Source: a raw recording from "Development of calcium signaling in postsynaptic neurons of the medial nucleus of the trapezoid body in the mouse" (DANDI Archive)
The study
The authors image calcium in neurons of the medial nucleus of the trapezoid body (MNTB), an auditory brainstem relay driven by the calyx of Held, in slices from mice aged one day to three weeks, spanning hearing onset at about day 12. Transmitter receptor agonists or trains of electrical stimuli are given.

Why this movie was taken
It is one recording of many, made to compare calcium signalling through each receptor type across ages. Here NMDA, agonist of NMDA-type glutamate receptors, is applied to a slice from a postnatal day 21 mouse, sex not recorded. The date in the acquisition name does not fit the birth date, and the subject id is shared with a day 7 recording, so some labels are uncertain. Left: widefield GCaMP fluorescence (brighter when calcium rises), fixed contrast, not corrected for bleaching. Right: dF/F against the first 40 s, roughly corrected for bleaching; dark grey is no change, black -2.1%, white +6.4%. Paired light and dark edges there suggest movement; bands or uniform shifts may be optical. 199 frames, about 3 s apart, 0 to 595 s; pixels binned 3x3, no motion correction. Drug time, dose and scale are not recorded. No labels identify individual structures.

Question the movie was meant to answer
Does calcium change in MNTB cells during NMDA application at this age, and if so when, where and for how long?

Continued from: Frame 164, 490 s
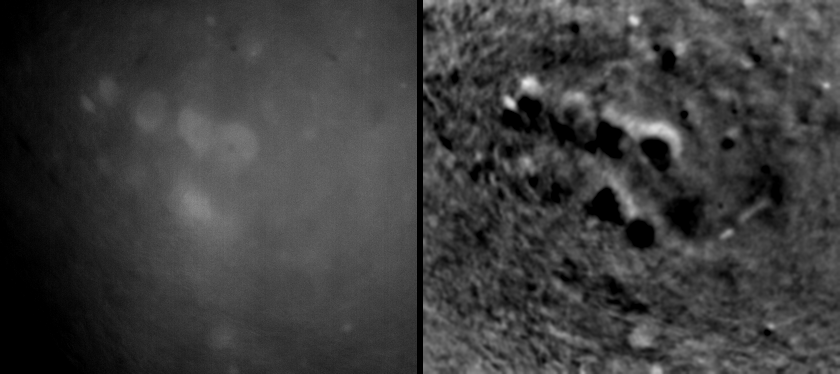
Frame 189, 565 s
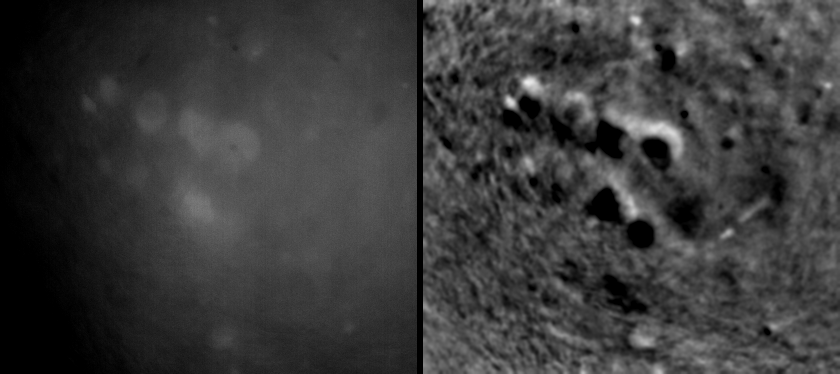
A rounded area below the lower pair, probably another deep cell, loses its GCaMP signal relative to nearby neuropil. The loss is rapid from about 490 s, reaches 1% by 510 s and then slows toward 1.4%, with no rise first and no recovery by 565 s. This is the pattern of the hazy cell lost after 200 s, and the slice moves little meanwhile, so membrane failure with indicator leakage is more likely than a focus change. It is not an NMDA calcium response, and whether NMDA, slicing damage or illumination injured the cell cannot be told.

The neurons of the cluster still show no NMDA-driven calcium rise over these 75 s: no soma or faint neighbour brightens as a whole. The slice drifts sideways by under 2 px, and by 565 s the bright rim reaches a little farther around the outer side of the upper outer soma, while a dim crescent inside its opposite edge becomes clearer. These edge changes fit continued creep or refocusing better than calcium entry, which should spread through the soma. The oval patch left of the lower pair looks broken up, but followed with the tissue it has not regained signal.

The dip at 553 s lies in the field margins, leaves the centre unchanged and is gone by 556 s, so it is optical.

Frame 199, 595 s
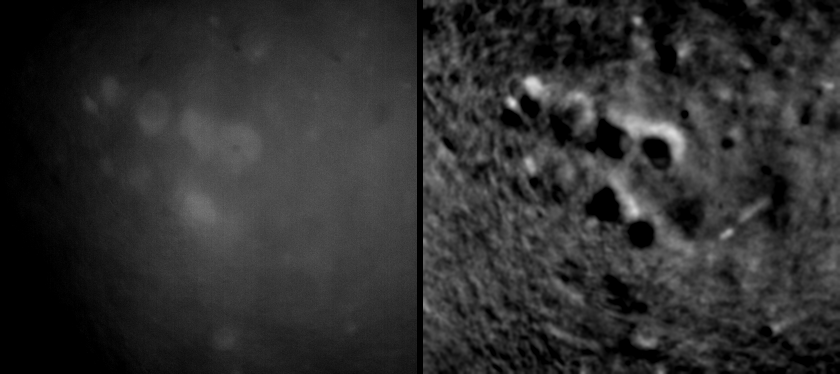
The neurons end the recording without a visible NMDA-driven calcium rise. From 565 to 589 s no soma or faint neighbour gains GCaMP signal, while the slice slides sideways by nearly 2 px, mostly within 15 s, faster than its earlier creep; the rims travel with the cells. At 595 s the field margins dim sharply and the centre hardly changes, as at 553 s, so this is optical.

The upper pair and one lower soma remain recognizable in raw fluorescence, whereas the lower outer soma is now only a blur. None of the four bright somata has gone dark abruptly, so gross rupture is unlikely in those. The hazy deep cells that lost signal earlier, beside and below the lower pair, have not recovered, which fits lasting loss of indicator from injured cells; no death marker confirms it.

Across the movie, raw soma signals followed with the drifting tissue show only slow decline, apart from about 0.5% shifts in several cells during the fast movement near 250 s that fit focus. A large or moderate sustained response is therefore unlikely even in cells below the dF/F display floor. Few NMDA receptors at this age, magnesium block or failed drug delivery could each explain this; the movie cannot separate them, and weak responses remain possible.

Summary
MNTB principal neurons relay calyx of Held input as precisely timed inhibition. NMDA receptors can admit calcium when agonist and co-agonist bind and depolarization relieves magnesium block, but no such entry is evident here. From 0 to 24 s the presumed principal somata are near rest. By 99 s GCaMP signal is about 1% below neuropil in the bright somata, without a preceding rise, and it goes on falling, probably through bleaching and focus. At 126–140 s the whole field dims and the slice lurches briefly. The tissue then deforms, fastest from about 180 to 270 s, carrying the cells about a quarter of a soma width, slows by 285 s, and creeps sideways to the end. The clearest cellular event is loss: a hazy, probably deep neuron beside the lower pair loses its signal from about 200 s within some 40 s, and another area below the lower pair does the same from about 490 s; neither recovers. A slower loss at a third site, from about 250 s, is less certain. Tissue-wide steps, as at 304, 397 and 478 s, and single-frame dips at the field margins are probably optical.

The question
The movie answers only partly. No whole-soma calcium rise is convincing at any time, so there is no response whose onset, location or duration can be given. Raw soma signals, followed with the moving tissue, decline throughout; the only rises, about 0.5% in several cells near 243–270 s, coincide with the fastest movement, are opposed by a fall in the lower outer soma, and fit focus. A sustained whole-soma rise much above 0.5% of total fluorescence would have shown. For comparison, one day 14 NMDA recording in the set shows clear whole-soma rises of roughly 2–3% against neuropil from about 170 s, and one day 21 recording shows gradual rises in several somata, so responses at this age are possible. A weak or slow response could still be hidden by bleaching, and a diffuse neuropil signal cannot be separated from illumination changes. Drug time and dose are unknown, the age label is uncertain, and this slice has no positive control, so it cannot establish that NMDA receptors are absent.

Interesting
1. Two blurred cells lose their light abruptly and for good. Small focus shifts should not erase such diffuse cells, and no pale surround appears, so membrane failure with indicator leakage is likeliest; confidence is moderate. Sibling recordings show the same sudden darkening, one from about 42 s, so NMDA need not be the cause. Cell death is common in acute slices [PMC11232372]. Test with propidium iodide, with vehicle or an NMDA blocker.

2. The upper outer soma becomes broader and rounder, by roughly a fifth, mostly before 230 s, and the lower outer soma blurs away while the faint upper neighbour sharpens. Tilt through focus explains all three; swelling could contribute to the first. Confidence in swelling is low. Test with z-stacks and a volume dye.

3. Late in the movie the upper outer soma holds a compact dark spot far smaller than a nucleus would be, within an otherwise filled body. It could be a nucleolus inside a GCaMP-filled nucleus, which in other work accompanies calcium overload and poor health [PMC11232372, PMC5904127]; a vacuole or overlying structure is also possible. Confidence is low. Test with a nuclear stain and confocal imaging.

